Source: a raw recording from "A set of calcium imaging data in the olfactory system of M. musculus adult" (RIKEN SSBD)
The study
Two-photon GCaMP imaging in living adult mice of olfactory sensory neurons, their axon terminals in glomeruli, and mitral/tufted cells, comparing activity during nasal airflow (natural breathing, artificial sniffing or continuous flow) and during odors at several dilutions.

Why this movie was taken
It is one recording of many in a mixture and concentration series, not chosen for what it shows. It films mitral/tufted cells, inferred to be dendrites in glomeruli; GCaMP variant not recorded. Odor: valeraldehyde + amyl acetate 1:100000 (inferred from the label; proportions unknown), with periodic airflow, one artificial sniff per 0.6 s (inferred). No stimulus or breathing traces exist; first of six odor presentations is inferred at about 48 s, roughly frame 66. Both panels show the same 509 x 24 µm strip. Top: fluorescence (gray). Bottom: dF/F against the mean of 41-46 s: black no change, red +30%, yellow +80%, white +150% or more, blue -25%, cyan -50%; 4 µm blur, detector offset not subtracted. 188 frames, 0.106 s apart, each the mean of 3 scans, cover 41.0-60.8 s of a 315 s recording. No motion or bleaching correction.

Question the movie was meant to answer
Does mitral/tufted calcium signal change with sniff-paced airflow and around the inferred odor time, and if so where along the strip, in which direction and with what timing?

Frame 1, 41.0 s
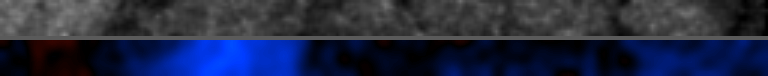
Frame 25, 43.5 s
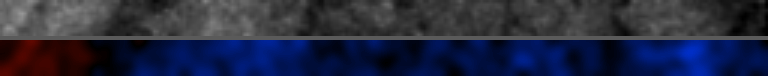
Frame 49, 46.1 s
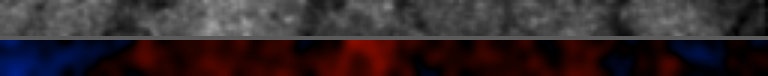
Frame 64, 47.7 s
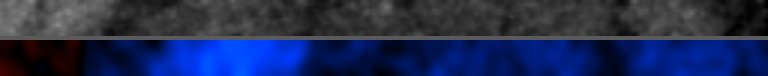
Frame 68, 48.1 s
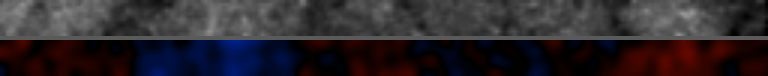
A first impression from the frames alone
Two neighbouring glomerular regions run nearly opposite through the whole sniff cycle. Seen: the end patch is low when its neighbour peaks (43.8, 45.4, 55.6, 56.2 s) and high when it troughs (48.3, 48.8, 59.0, 60.8 s), before and after the odor. The mirror is inexact: at 54.3-54.4 s the end patch falls while the neighbour is only reaching its mean, and at 57.8 s it eases while the neighbour still falls. Known: in other work mitral and tufted cells lock to different sniff phases. Inference: separately timed input, a different mitral/tufted mix, or phasic inhibition. Inhibition triggered by the neighbour's peak fits poorly because the decline can start first. Opposite focus changes during airflow-locked depth movement are the main non-neural rival.

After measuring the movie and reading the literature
Neighbouring smell-map regions rise and fall in opposition
In one mouse's olfactory bulb, two side-by-side regions brightened at opposite moments of every artificial sniff counted (27 of 27 cycles in each of two pulsed-air recordings) but not when air flowed steadily, which fits the known rule that bulb neurons prefer different moments of the sniff.

A mouse samples air in sniffs, and its olfactory bulb is paced by them even with no added odor. Tests that would settle the cause here (an inert fluorophore, a z-stack, a GABA block) cannot be run on these files, and a focus proxy that could be run came out partly against a purely neural reading: fine texture relative to brightness also follows the sniff, by 4-8% in the end patch.

The observation itself is solid. Every region on the strip pulses at 1.67 Hz, matching the inferred 0.6 s sniff. The end patch (A) ran opposite to its neighbour (B) in 27 of 27 odor-free cycles, by 175 deg on average, and the phase reverses at a boundary near 70-75 um. The quoted frames are right, inexact ones included. The idea that A's decline starts first is weak: the lead at the peak is about 38 ms, less than one frame, and not clear in the second trial.

The second periodic trial repeats it (27 of 27 cycles); continuous airflow does not (15 of 27, chance). The opposition is therefore tied to pulsed airflow in this one field, with two trials that are not independent animals. Averaging three scans cannot reverse phase, and there are no duplicate frames.

A neural origin is likely (about 80%), not shown. Lateral shifts of 0.3 um predict at most 1.4% change locally, against 11-16% measured, and all parts of A, including its dim seam, share one phase. But an apparent sniff-locked shift exists, texture varies with the sniff, and pulses could move tissue in depth, which was not measured.

On mechanism, B is not A's special partner: other regions hold their own phases, peaking 31 to 54 deg after B, so A reads best as the extreme of a set of glomerular phases. Direct inhibition by B lacks reproducible support. Isolated negative couplings just pass the null limit at different lags in the two trials, a positive one appears here too, and none appears in continuous flow. Whether A is excited late or suppressed is open, because brightness drifts between trials.

The kind of finding is known. The likely source, Iwata et al. 2017 (inferred, not read), is titled for mechanosensory phase coding. The nearest paper opened, PMC7378796, shows that without odor, mitral and tufted cells prefer different sniff phases in calcium, and clean-air inhalation can suppress bulb output cells (PMC6597857). What is left as new is only this adjacent opposite pair, in one field, which I did not find in the passages read.

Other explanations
1) Airflow-locked focus or lateral motion (about 15%). For: apparent sniff-locked x shift of 0.19-0.29 um here against 0.03-0.05 um in continuous flow; sniff-locked texture change above; continuous flow does not exclude pulse-driven motion. Against: a 0.3 um lateral shift predicts at most 1.4% locally and 0.14% over A, against 11-16% measured; 97% of A pixels share one phase; A's texture rises with its brightness by a similar or somewhat larger factor (17-21% against 13%), as a gain change would, though a focus change could do so too. Depth is not measured. 2) Inhibition of A by B as main cause (about 10%). Against: after removing the mean cycle, B does not reproducibly precede a lower A, and shows no coupling in continuous flow although B still varies (CV 0.14). For: isolated negative values just past the null limits, -0.25 at lag 0 here and -0.21 at lag 4 in the other trial (null -0.20), at different lags; here lag 3 is positive, +0.24 (null +0.17). Sniff-locked inhibition from pooled or unseen glomeruli remains possible. 3) Different mitral/tufted mix: fits the known split, untestable here. 4) Detector undershoot (<2%): A rises by 0.14 to 0.22 when D is brightest. 5) Frame averaging, duplicates or saturation: excluded.

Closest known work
Nearest opened: PMC7378796 ('Ackels et al. 2020' by my inference): two-photon GCaMP6f without odor; OSN glomeruli and M/T cells lock to sniffs; tufted peaks cluster near 280 ms, mitral peaks are dispersed, and preferred phases of the two types differ widely. Same: baseline sniff-phase diversity in calcium. Differs: natural breathing; M/T results by soma, not by neighbouring glomerular territory. Left as new: only this adjacent opposite pair, in one field. PMC6597857 (opened): artificial inhalation; phasic suppression linked to clean air in 21/231 superficial tufted and 2/89 mitral cells. Differs: 0.25 Hz inhalation, somata. PMC8059884 (opened): glomerular glutamate onto M/T dendrites, occasional inhalation-locked decreases attributed to clean air. Differs: glutamate, odor trials. PMC3610170 (opened): sniff-locked M/T glomerular signals; no opposite pair in the passages read. PMC10957668 (opened): review, mitral and tufted cells fire at different respiratory phases. Iwata et al. 2017: no PMC copy found, NOT opened; probable source.

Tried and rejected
Lateral motion as cause: predicted change too small; estimator checked on an imposed 1.99 um shift, recovered as 1.97 um. Focus proxy by texture contrast: found a sniff-locked change, so focus is NOT rejected. Cycle-to-cycle inhibition of A by B: no reproducible lagged correlation, while the same test finds A1-A2 coupling of 0.81-0.92. Polarity of A from continuous-flow brightness: defeated by drift. Detector undershoot: rejected by odor response sign. Frame averaging as cause: rejected. Checks failed on code errors and were redone; a check was refused, searches used up. Not possible: full 315 s phase map, inert channel, z-stack, other sniff periods, GABA block.

